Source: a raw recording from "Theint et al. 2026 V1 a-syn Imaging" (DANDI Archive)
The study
Lewy body dementias involve alpha-synuclein aggregates in cortical neurons and impaired visual perception. Thy1-jRGECO1a mice were injected in primary visual cortex (V1) with alpha-synuclein pre-formed fibrils, which seed aggregates, or a control solution, and imaged awake through a cranial window over the following months.

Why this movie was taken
It is one of many recordings of spontaneous or grating-evoked activity, collected to compare activity with and without this pathology. Here an awake, head-fixed mouse faces a black screen, 5 months after injection; the file does not say which injection it got. Two-photon imaging, upper layers of V1. The red calcium indicator jRGECO1a brightens when neurons and their processes fire; it does not report aggregates. Left: fluorescence, fixed contrast. Right: same field, rise above each pixel's 30th percentile in the clip (dF/F), black 0% to white +60%; faint flickering grain is photon noise. Pixels 1.1 µm. 150 frames, 0.4 s apart (four raw 10 Hz frames averaged), 0 to 59.6 s, an excerpt of a 3000-frame recording. Frames were rigidly aligned; motion in depth remains and bleaching is uncorrected. Brief events are blurred by averaging. No stimulus times. The picture may be rotated or mirrored.

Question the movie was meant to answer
What spontaneous activity do neurons in this field show without a visual stimulus: which brighten, when, how often, and together or separately?

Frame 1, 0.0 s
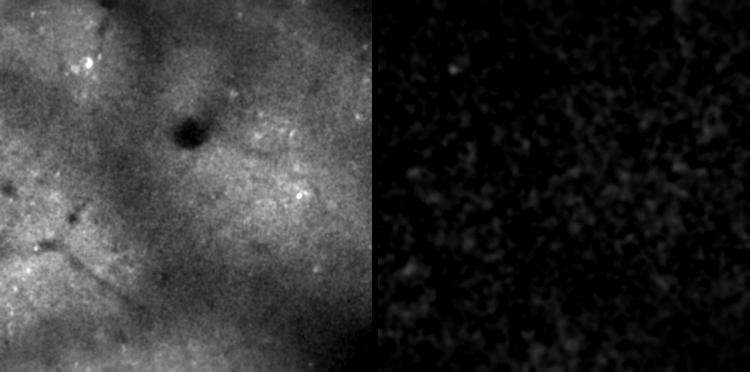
The tissue is the upper layers of visual cortex in an awake mouse, where excitatory neurons carrying jRGECO1a under the Thy1 promoter send dendrites and axons through a dense neuropil. When a neuron spikes, calcium enters through voltage-gated channels, binds the sensor and brightens it within tens of milliseconds. The signal fades quickly once spiking stops: half of it is lost in 0.1–0.2 s in Thy1-jRGECO1a mice (PMC6181368) and in about 0.4 s after viral expression (PMC4846379), so a neuron that stays bright for over a second is probably still spiking. Even facing a black screen, V1 stays active through recurrent cortical input, thalamic drive and arousal or movement signals. The recording asks which elements fire in that state, and whether alone or together; alpha-synuclein seeding could alter this, but the injection here is unknown.

Most of the resting signal comes from finely textured neuropil, with few clearly outlined cell bodies, so much of the activity may appear in processes. The round dark gap is probably a vessel cut across, and the thin branching dark lines smaller vessels, since blood carries no sensor. A few compact bright spots could be labelled processes, sensor trapped in lysosomes (PMC4846379) or autofluorescent lipofuscin; brightness alone does not show firing. The dF/F map holds only weak, scattered grain, so the field is near baseline, with no convincing cell-sized or population event.

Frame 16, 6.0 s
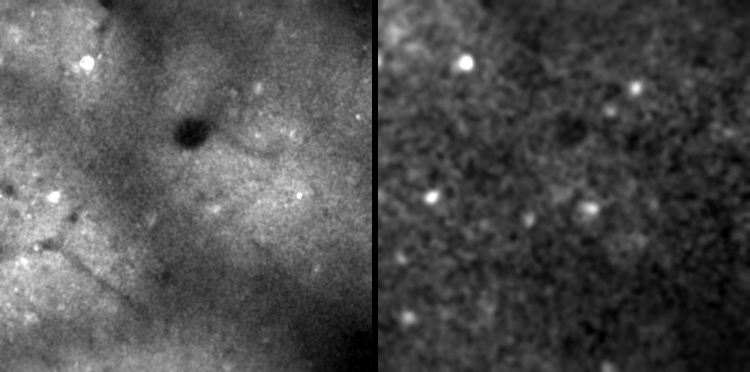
Neurons in this patch move from scattered, individual firing to a shared event. Around 0.8–2 s, the element in the bright upper cluster brightens, and by 2 s a few others join it across the field. They largely fade by 3.2 s, different ones appear at 4 s, and at 4.8 s the field is almost silent. At 6 s at least five compact spots are bright together and the neuropil is raised almost everywhere. Several are repeat responders, including the upper-cluster element and one left of the small branching vessels.

The active spots are roughly cell-body sized, so my earlier emphasis on processes was too strong: somata that are dim at rest stand out when they fire. The neuropil rise probably reflects many axons and dendrites active together, perhaps driven by recurrent input or arousal. The large vessel stays dark in dF/F, which argues against a simple gain change, though slight movement in depth could add to the diffuse rise.

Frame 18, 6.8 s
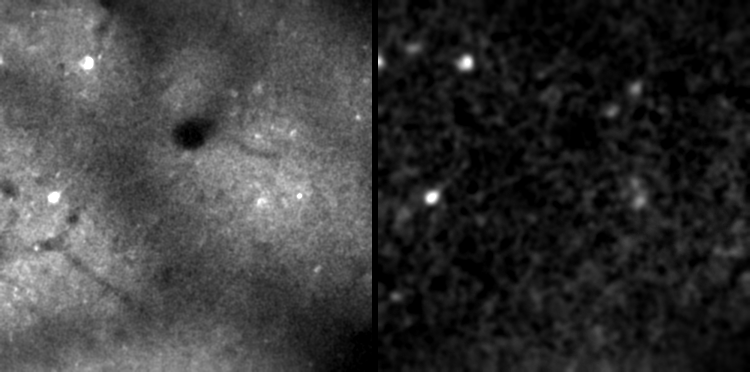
The shared event breaks up within 0.8 s: the neuropil loses about two thirds of its rise, while a few neurons stay active. The upper-cluster cell and the one left of the branching vessels remain at the ceiling of the display through 6.8 s, so their peaks cannot be timed, but both clearly outlast the neuropil. With a sensor that halves its signal in 0.1–0.2 s, that suggests continued spiking rather than leftover calcium from a single shared volley. A faint streak beside the cell near the vessels could be a proximal dendrite filling with calcium.

Other participants drop out at different rates. The cells below the large vessel lose half or more of their signal by 6.4 s and the lower-left cells are nearly gone, whereas the neighbouring pair beyond that vessel fades more slowly. From 6.4 s a weaker signal appears near the bright fixed spot, so membership is shifting. The large vessel and the fixed bright puncta hold their size and brightness meanwhile, so the neuropil drop probably reflects less activity in axons and dendrites.

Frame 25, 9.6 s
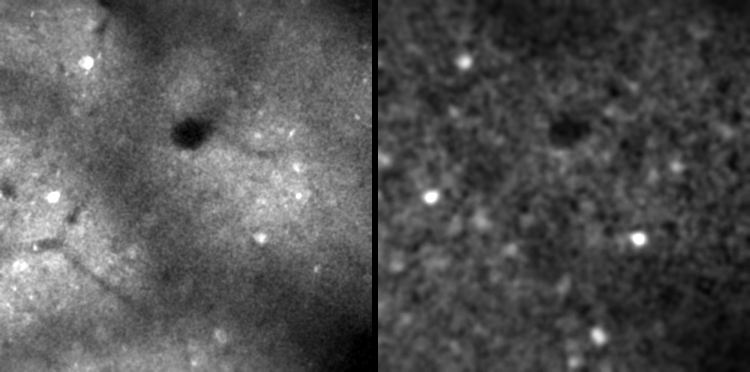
The network goes quiet and then starts a second shared event with a partly new cast. The neuropil is near baseline from 7.2 to 8.0 s, while the upper-cluster cell and the one left of the branching vessels dim without returning fully to rest, so their spiking has probably slowed rather than stopped. Both are strong again at 8.4 s, rising together, which hints at common input or coupling.

A cell well below the large vessel, on its far side, switches on abruptly at 8.4 s, with another fainter one near the lower edge. The far-side cell loses about half its signal by 9.2 s and regains it at 9.6 s, when the neuropil rises across the field and about fifteen soma-sized elements are active. The sensor is fast enough for that dip to be a brief pause in spiking. The upper-cluster cell weakens as the neuropil climbs, and fixed bright puncta do not brighten with it, so this is not a uniform gain change. The simplest reading is that many axons, dendrites and somata become active together.

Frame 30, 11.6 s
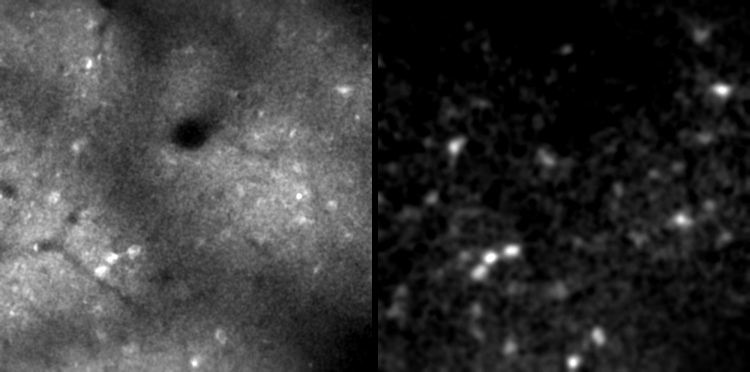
Activity passes from one set of neurons to another as recruitment builds to a large shared event. The upper-cluster cell fades from 9.6 s and is at rest by 11.2 s; the one left of the branching vessels weakens later and is still faintly raised at 11.6 s. Both declines are far slower than the sensor's own decay, so spiking probably tapers off. The cell on the large vessel's far side stays bright until 10.8 s, then declines. Meanwhile a row of neighbours beside the branching vessel builds from 10.0 s and stands out as three bright spots by 11.6 s. Shared local input could recruit them, though their overlap also fits a soma with its processes. From 10.8 s another cell brightens with a short tail, probably a proximal dendrite.

At 11.2 s neuropil reaches its highest level so far, a cell near the far upper edge joins, and the lower-edge pair brightens again. About two dozen soma-sized elements are active at 11.2–11.6 s, against eleven at 6.0 s, so the network is broadly engaged. By 11.6 s neuropil has collapsed while many cells stay bright, as at 6.8 s. The large vessel's section has grown by 10–20% since 10.8 s, so dilation or a small depth shift may contribute to the drop.

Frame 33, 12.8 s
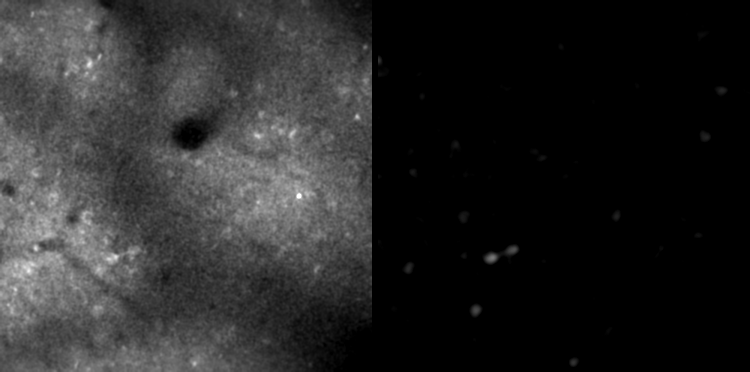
The shared event ends and the patch goes quiet in two steps. By 12.0 s the neurons active at 11.6 s have mostly dimmed, including the row beside the branching vessel and the cell with the tail, while weak neuropil signal lingers in the lower field. The lower-edge cell holds on longer. By 12.4 s the neuropil has dropped too, so far that even its noise grain disappears.

Less synaptic drive would explain much of this, and jRGECO1a clears fast enough in Thy1 mice (half in 0.1–0.2 s, PMC6181368) to follow it frame by frame. The upper cluster now shows separate fine spots because its main soma has sunk to its lowest level, leaving the fixed puncta around it in view. The large vessel's section stays about 20% larger than before, and the tissue darkens as a whole. Dilation following the burst, with more blood absorbing light, or a small depth shift could therefore deepen the apparent silence.

Weak signals survive: the two members of the row farther along stay visible while the third vanishes, and a cell below them remains. That mildly favours separate neurons over one soma with its processes.

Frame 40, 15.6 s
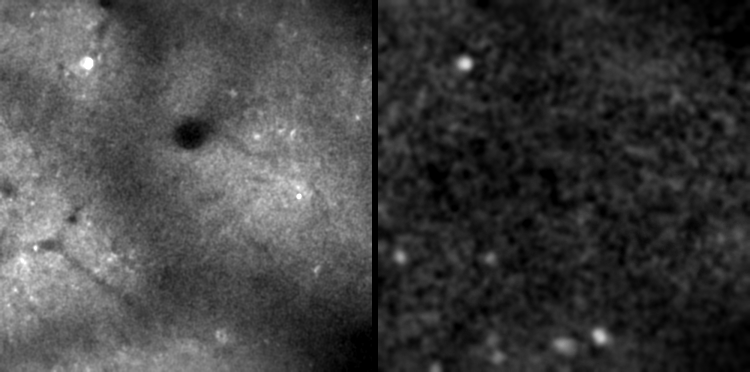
The patch finishes going silent, then restarts with a partly familiar cast. One row cell beside the branching vessel holds its weak signal through 13.2 s while its neighbour fades, and by 13.6 s almost nothing rises above baseline and the tissue is at its dimmest. At 14.4 s neuropil returns first in the upper and near-side field, with a row cell, a cell at the lower edge and one beside the bright fixed spot; this last cell peaks at 14.8 s and mostly fades within 0.4 s. By 14.8 s the upper-cluster cell brightens, together with a smaller neighbour in its cluster.

The upper-cluster cell strengthens through 15.6 s, even as neuropil dips at 15.2 s and recovers, suggesting continued spiking. Another lower-edge cell also persists from 14.8 s and a neighbour joins it at 15.6 s. It forms a ring in the fluorescence, as expected of a soma whose nucleus excludes the sensor.

The large vessel is back to its usual size by 14.0 s, and fixed puncta hold steady as neuropil swings. The swings from 14.4 s on are therefore probably real changes in axons and dendrites, which the sensor is quick enough to follow, although persistent cells remain the firmest evidence of firing.

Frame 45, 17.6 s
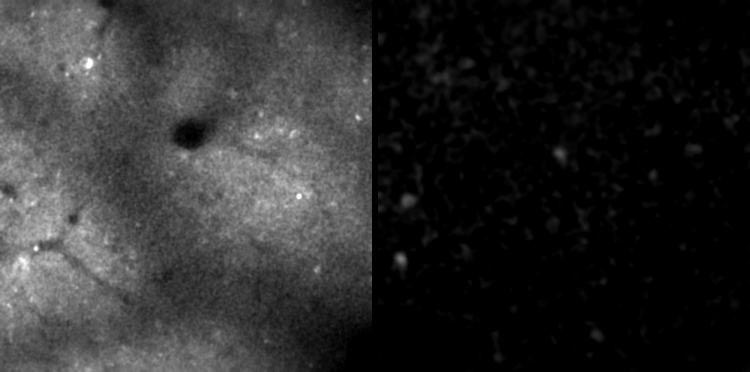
The last event winds down into sparser firing, with cells dropping out on their own schedules. The upper-cluster cell dims at 16.0 s, is almost lost by 16.4 s and flickers once more at 16.8 s, while one ring-shaped lower-edge cell persists and its neighbour drops out and briefly returns. Two cells near the branching vessels are bright at 17.2 s. One, just below them, has been active since 14.8 s and strengthens again; the other, about 25 µm beyond the cell left of the branching vessels, joins at 17.2 s. Both outlast the neuropil collapse at 17.6 s, which favours real spiking. The cell left of the branching vessels, a partner of the upper-cluster cell in both earlier shared events, stays at rest, so that coupling is loose.

A spot against the large vessel also appears at 17.2 s and halves by 17.6 s. It sits where a weaker signal appeared at 9.6 s, so it may be a neuron beside the wall.

Neuropil falls, returns and falls again between 16.0 and 17.6 s while fixed puncta hold steady, so the swings probably reflect changing activity in processes. The ring soma becomes indistinct as its own signal falls.

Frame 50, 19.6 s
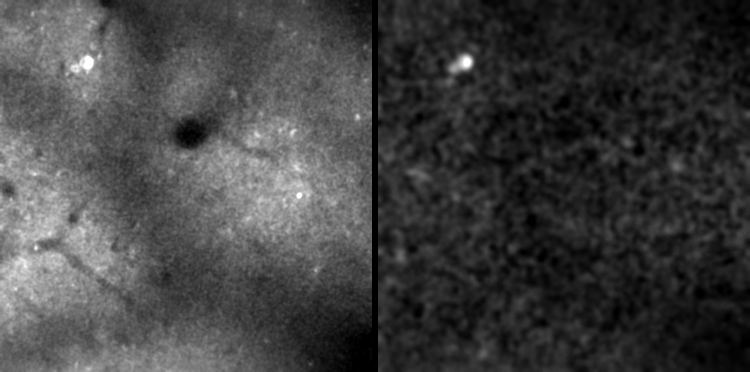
Neurons finish dropping out, the patch goes silent, and then the upper-cluster cell leads a new event almost alone. The two cells near the branching vessels fade between 17.6 and 18.0 s, while a soma-sized spot between the upper cluster and the large vessel and a pair near the lower edge appear. The lower-edge pair is gone by 18.4 s; the other weakens over about 0.8 s, so it probably fires slightly longer. By 18.8 s almost nothing exceeds baseline.

At 19.2 s neuropil returns and the upper-cluster cell begins to brighten, becoming intense by 19.6 s, far above the diffuse rise. That favours a strong burst. The element beside it brightens too and shows a ring with a dark centre, so it is a neighbouring soma rather than a process. It was also raised without the main cell at 3.6–4.4 s, so the two are separate and only sometimes fire together.

Few other cells join, so widespread neuropil signal need not mean broad recruitment of local somata. The large vessel and fixed puncta barely change, so that diffuse rise probably reflects axons and dendrites, perhaps carrying input from elsewhere.

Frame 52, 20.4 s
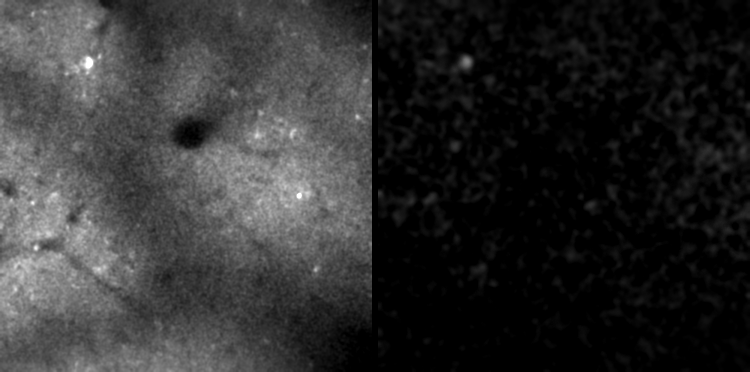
The upper-cluster cell's burst ends and the patch falls quiet again, with no wider recruitment. The cell stays near its peak at 20.0 s, consistent with spiking for much of a second, then drops by more than half by 20.4 s. The sensor loses half its signal in 0.1–0.2 s, so the remnant suggests a little further spiking rather than slow clearance. The ring-shaped neighbour in the cluster, already weaker at 20.0 s, falls close to baseline first, as a separate neuron with a shorter burst would.

At 20.0 s the outer cell left of the branching vessels, the one that joined at 17.2 s, brightens modestly, then is almost gone 0.4 s later. Its return to the same place makes a brief firing event more likely than noise. Neuropil remains raised through 20.0 s and then collapses, most completely in the lower field. The large vessel's size does not change measurably at that moment, so the collapse is probably a real fall in activity of axons and dendrites.

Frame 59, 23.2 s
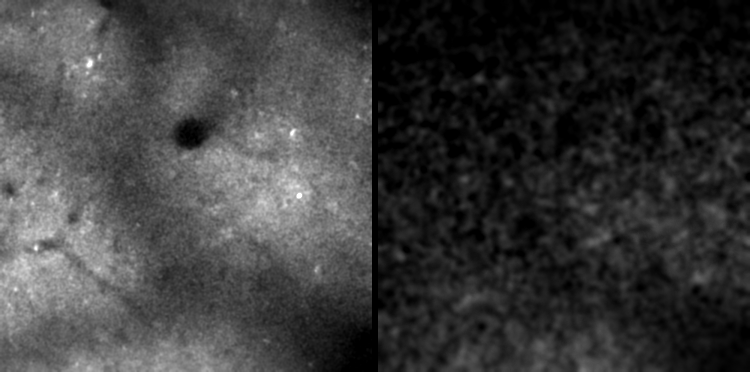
Activity becomes sparse and staggered, with single cells or small groups firing briefly and no sustained shared event. At 20.8 s two cells near the branching vessels brighten as the upper-cluster remnant fades. At 21.2 s a different cell, close to the bright fixed spot, brightens while the neuropil is low, so it needs no broad rise around it. At 22.4 s the upper-cluster cell, one of the pair near the branching vessels, a cell below the large vessel and a ring-shaped lower-edge soma are active together. By 22.8 s all have largely faded, replaced by two spots between the upper cluster and the far upper edge, one with a streak that suggests a process. By 23.2 s both are nearly gone.

Brief, weak spiking driven by local input would fit, since the sensor clears a short burst within one or two frames. Neuropil rises and falls between consecutive frames in the same way, without matching changes in the large vessel or fixed puncta. The upper cluster shows its fixed fine spots at 23.2 s because the main soma is at rest. The cell near the branching vessels recurs at the same place, which strengthens the case for firing.

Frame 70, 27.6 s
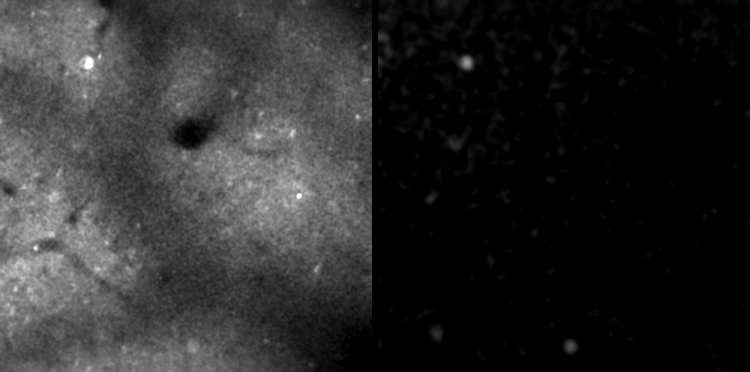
The patch moves from near silence into staggered firing dominated by one neuron. The upper-cluster cell is raised at 24.0 s and strong through 24.8 s, falls near baseline at 25.2 s, is strong again at 26.0 s, weakens by 26.8 s and brightens once more at 27.2–27.6 s. These look like three separate bursts within 4 s, each lasting longer than the sensor's decay, so each probably contains several spikes.

Other cells join only briefly. One near the bright fixed spot is active at 24.0 s, and by 24.8 s a few weaker ones have replaced it. A cell beyond the large vessel and another near the lower edge strengthen together at 26.0 s, as neuropil rises mainly in the lower field and far side. Shared local input is plausible, but both are lost by 26.8 s.

At 27.2 s two different lower-edge cells brighten with a diffuse rise. By 27.6 s neuropil has collapsed, yet the upper-cluster cell is still bright and these lower-edge cells stand out as they fade, so their signal is not a general brightening. The large vessel keeps its size, so the collapse needs no depth shift.

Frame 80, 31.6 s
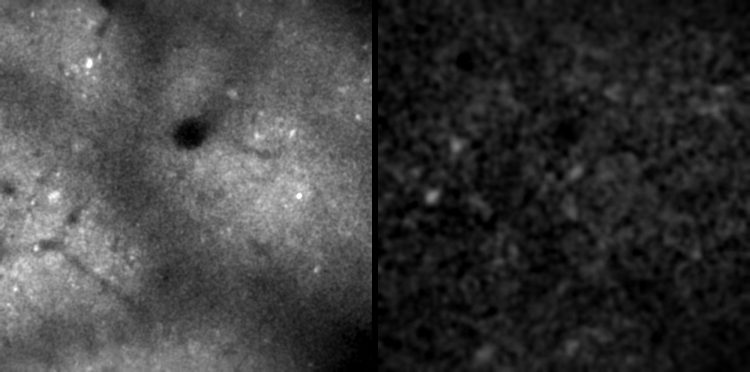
The patch passes from weak, scattered firing to two diffuse rises with different leading cells. The upper-cluster cell is at rest by 28.4 s. Several weak cells beyond the large vessel brighten at 28.4 s and mostly fade by 28.8 s, though one near the far edge persists, as does another near the opposite edge. At 29.2 s a small group stands out: the cell left of the branching vessels, the one between it and the upper cluster, and a member of the row beside the branching vessel.

At 30.4 s neuropil rises field-wide and the upper-cluster cell reappears. It brightens further at 30.8 s as neuropil falls, favouring renewed spiking. By 31.6 s neuropil is high again, but that cell has dropped back, while the cell left of the branching vessels, the one between it and the upper cluster, and a weaker one below the large vessel stand out. Shared drive could therefore engage different cells each time.

The upper-cluster cell looks dark in dF/F at 31.6 s because it is at its usual resting brightness while the neuropil around it is raised. Its silence in this rise is therefore probably real.

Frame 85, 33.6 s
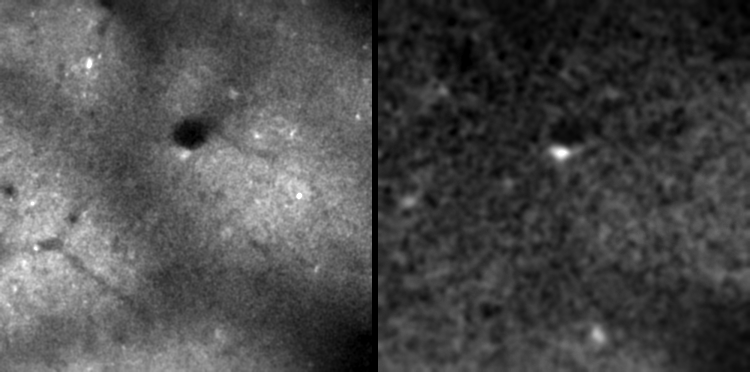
Neurons fire in succession, with newly prominent cells taking over while the upper-cluster cell stays mostly quiet. Neuropil collapses at 32.0 s, mostly beyond the large vessel. At 32.4 s a soma between the branching vessels and the large vessel brightens together with an elongated element on the far side, while both cells of the upper cluster rise weakly. The soma halves by 32.8 s and the far-side element falls further, as expected after a short burst with this fast sensor.

A lower-edge soma fires longer: it strengthens from 32.8 to 33.2 s and stays bright at 33.6 s, while neuropil first stays low and then rises. The soma between the large vessel and the far upper edge is active at 33.2 s. A spot against the large vessel starts weakly at 33.2 s and is intense by 33.6 s. It outshines nearby neuropil in the fluorescence itself, so it is more than ordinary tissue displaced at the wall; it is probably a neuron bursting beside the vessel. The vessel's section does not change measurably. At 33.6 s the outer cell left of the branching vessels also brightens, as it did with the vessel-side spot at 17.2 s, so the two may share input.

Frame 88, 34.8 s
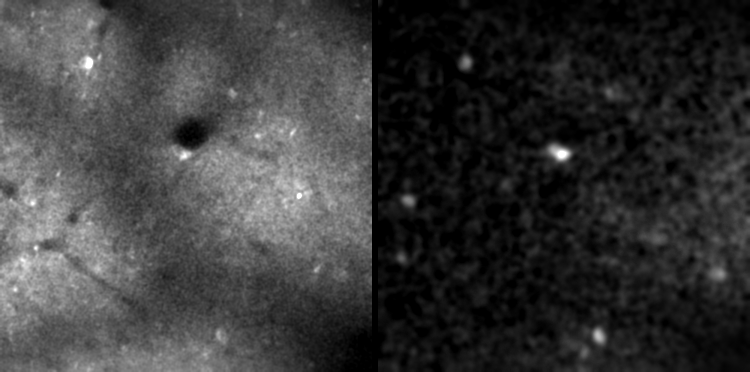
A few neurons keep firing while the surrounding neuropil falls quiet. The cell beside the large vessel stays intense for the whole 1.2 s, several times the sensor's decay, so it probably spikes repeatedly. The vessel outline changes little meanwhile, strengthening the case for firing over tissue displaced at the wall. The lower-edge soma, now a clearer ring, peaks at 34.4 s and weakens by 34.8 s.

The outer cell left of the branching vessels loses half its signal at 34.0 s, then brightens at 34.4 s, probably with new spikes, while a far-side cell builds from 34.4 s. Both are active alongside the vessel-side cell, which hints at a small group with shared input. Neuropil drops first in the upper field and by 34.8 s lingers mainly on the far side, so these cells do not simply follow it.

The upper-cluster soma stays at rest until 34.4 s and rises in dF/F at 34.8 s as neuropil falls, most simply a weak new burst of its own.

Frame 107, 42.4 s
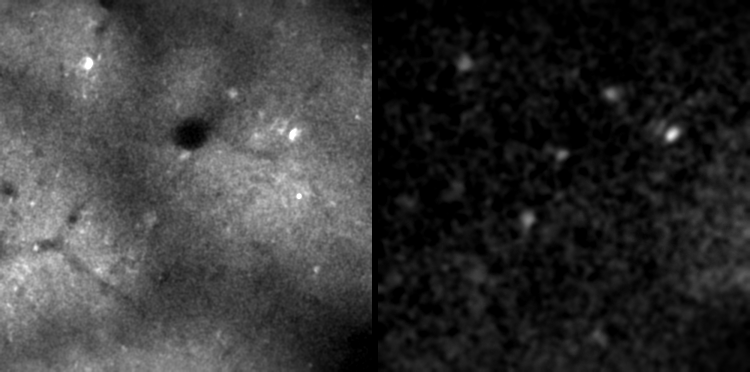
Activity passes between small groups, mostly on and beyond the large vessel. The vessel-side cell is much weaker by 36.0 s, when a soma between the vessel and the far upper edge is active with a faint streak, probably a dendrite carrying calcium. That soma stays bright through 37.6 s while the upper-cluster cell is also raised, fades by 38.0 s and is bright again at 40.8–41.2 s, so it probably fires in separate bouts.

The vessel-side cell bursts again at 38.8–39.6 s. At 39.6 s the outer cell left of the branching vessels fires with it, as at 34.4–34.8 s, joined by a far-side cell. The repeated pairing suggests that they share input.

At 40.0 s three neighbouring spots beyond the vessel, including that far-side cell, are bright together while neuropil is low. Only the outermost stays clear at 40.8–41.6 s; at 42.0 s it and the middle one are intense, and by 42.4 s only the outermost remains strong. Shared local input with separate firing fits best.

The cell below the vessel is active at 36.0 s and again at 42.4 s. The upper-cluster cell is at rest at 38.4 s, so it looks dark against raised neuropil, then fires again from 40.0 s.

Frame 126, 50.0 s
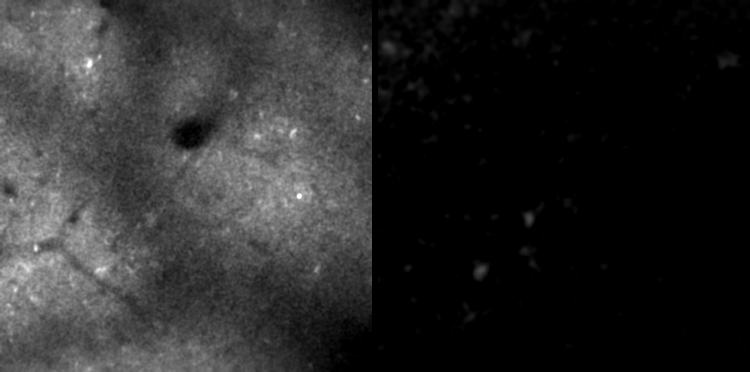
The patch falls from scattered firing into near silence, with the upper-cluster cell still the main repeat responder. By 43.6 s the outermost far-side cell has returned to baseline, while the soma between the large vessel and the far upper edge stays bright, probably through further spiking, and a lower-edge cell joins it and lasts about 1 s. The upper-cluster cell is faint then, strong at 44.4–44.8 s, weak or silent at 45.6–47.6 s and strong again at 48.0–48.8 s, consistent with separate bursts. By 48.8 s the second comes with little signal elsewhere, so it needs no shared event. Conversely, neuropil rises at 47.6 s with only weak somatic signals.

At 49.2–49.6 s a small group brightens: the cell below the large vessel, a lower-edge cell and one member of the row beside the branching vessel. By 50.0 s nearly all neuropil signal is gone, and the first and last of these remain weakly visible, as expected of cells fading after brief firing. The upper cluster shows its fixed fine spots because its main soma is at rest. The large vessel's section is only slightly enlarged, so any depth shift is probably small.

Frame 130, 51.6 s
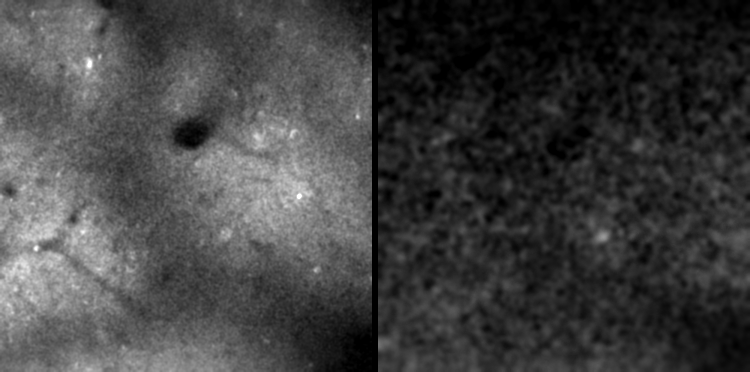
The patch leaves its silence with one isolated burst, followed by a diffuse rise that recruits few visible somata. The upper-cluster cell brightens abruptly at 50.8 s while the surrounding neuropil is still low, weakens by 51.2 s and is at baseline by 51.6 s. A single short burst, then calcium clearance over less than a second, would fit, unlike its earlier prolonged activity. A spot near the bright fixed spot flickers at 50.4 s, too briefly to call firing with confidence.

As that burst fades, neuropil rises from 51.2 s, first in the lower field, then across most of the patch by 51.6 s. A soma beyond the large vessel, toward the lower edge, brightens modestly with it, as it did at 26.0 s, and is faintly ring-shaped in the fluorescence, so weak spiking is plausible. The large vessel and fixed puncta show no clear change, so refocusing is an unlikely cause of either rise. The opposing time courses again suggest that the upper-cluster cell need not follow the diffuse signal.

